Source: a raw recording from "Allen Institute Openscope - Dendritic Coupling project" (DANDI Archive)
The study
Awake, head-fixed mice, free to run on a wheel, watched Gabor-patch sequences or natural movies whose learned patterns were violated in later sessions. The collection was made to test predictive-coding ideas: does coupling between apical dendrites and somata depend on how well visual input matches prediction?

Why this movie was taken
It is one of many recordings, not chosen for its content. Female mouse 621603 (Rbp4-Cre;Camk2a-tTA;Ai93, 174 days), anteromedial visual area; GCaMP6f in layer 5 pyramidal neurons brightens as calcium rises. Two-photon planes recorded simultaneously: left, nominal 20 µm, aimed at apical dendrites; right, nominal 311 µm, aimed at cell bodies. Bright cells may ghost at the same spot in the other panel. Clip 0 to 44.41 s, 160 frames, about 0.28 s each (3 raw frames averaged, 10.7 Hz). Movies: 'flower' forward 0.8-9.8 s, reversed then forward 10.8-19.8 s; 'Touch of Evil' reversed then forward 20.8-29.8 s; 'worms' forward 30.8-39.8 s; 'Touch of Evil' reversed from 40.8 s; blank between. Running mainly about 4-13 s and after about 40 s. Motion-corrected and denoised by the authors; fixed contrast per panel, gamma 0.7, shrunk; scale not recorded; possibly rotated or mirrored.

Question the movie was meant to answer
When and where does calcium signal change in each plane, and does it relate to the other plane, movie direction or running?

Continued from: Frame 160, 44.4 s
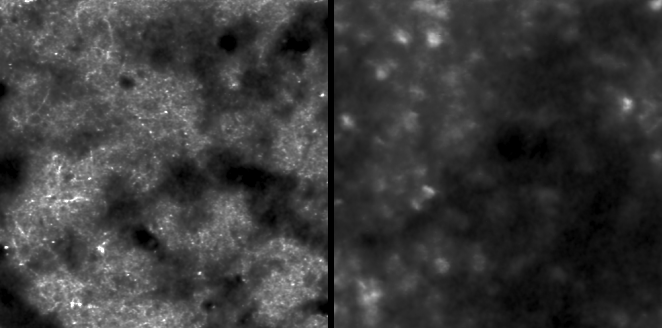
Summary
Layer 5 pyramidal neurons integrate input at the soma and in apical tufts, linked by backpropagating and dendritic spikes. Here they worked sparsely: single somata or small groups brightened over a few frames, probably through spike bursts, and mostly cleared calcium within a second or two while others took over.

Against this background, particular tuft branches lit repeatedly with the same somata. An upper-right branch rose with one top-edge soma at 3.1, 16.8 and 29.9 s. Mid-right and central segments rose with the left-flank soma at 4.5 and 8.1 s. Upper-left branches rose with a near-top soma at 6.7-7.0, 27.1 and 39.9-40.2 s, and a lower-left set with a left-edge soma at 4.5, 9.2, 10.9, 24.3 and 42.5 s. Tuft signal usually faded first, probably because thin branches clear calcium faster. Weaker somatic bouts often lacked the branch. One upper-left dendrite lit at 14.5 and 31.6 s with no deep partner. Activity thinned after running stopped near 13 s, and was strongest from 39.9 s to the end.

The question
Partly. When and where is clear: brief, scattered bouts in both planes, many shared between a recurring branch and soma. Repetition, at laterally separate positions that rule out ghosting, makes coupling or shared input likelier than coincidence. It stays unproven because no branch can be traced to its soma. Published work found layer 5 tuft events almost always accompanied by somatic ones, while about 40% of somatic events were lost before the tuft, with locomotion raising activity but not coupling [PMC6974354]; the pattern here agrees. Running or arousal probably favours activity: active tuft area averaged about 1.0% from 4.4 to 13.3 s, 0.13% at rest to 40 s, and 2.3% thereafter. Both planes also rose around running in this mouse's V1 recording six days earlier. Running is not required, since 0.65% was active before the first run. Direction is unanswered: the reversals were not timed in these notes and repeats are too few. Film onsets evoked no consistent population response, and several rises began during blanks. Prediction mismatch cannot be tested here.

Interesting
1. Tuft invasion may depend on burst strength. The left-flank soma's strong bouts at 4.5 and 8.1 s came with branches, its weaker ones at 18.2, 24.9 and 27.7 s with little or none. The upper-left soma's 5.0 s burst came with a curved branch, its weaker bursts at 19.6 and 34.9 s did not. Confidence is moderate for the pattern, low for branch ownership. Tracing the arbor through a z-stack, then patching soma and dendrite, would test this.

2. Two distinct lower-left groups recur. One lit at 4.5, 9.2, 10.9, 24.3 and 42.5 s; the other, with an elongated deep patch, at 0.6, 3.1, 40.2, 41.9 and 44.4 s. They appeared in blanks, under different films, running and still. Recurrence is fairly secure; its source is not. Many repeats with running matched, and silencing of feedback axons, would test whether shared input drives them.

3. One upper-left dendrite lit twice, at 14.5 and 31.6 s, with no matching soma, and another stayed lit from 42.2 to 43.3 s as a nearby soma held a matching plateau. The first is a candidate local dendritic event, the second a candidate coupled one. Confidence is low for both causes. Faster imaging of traced cells, with NMDA receptors or dendritic calcium channels blocked locally, could separate dendritic spikes from backpropagation.

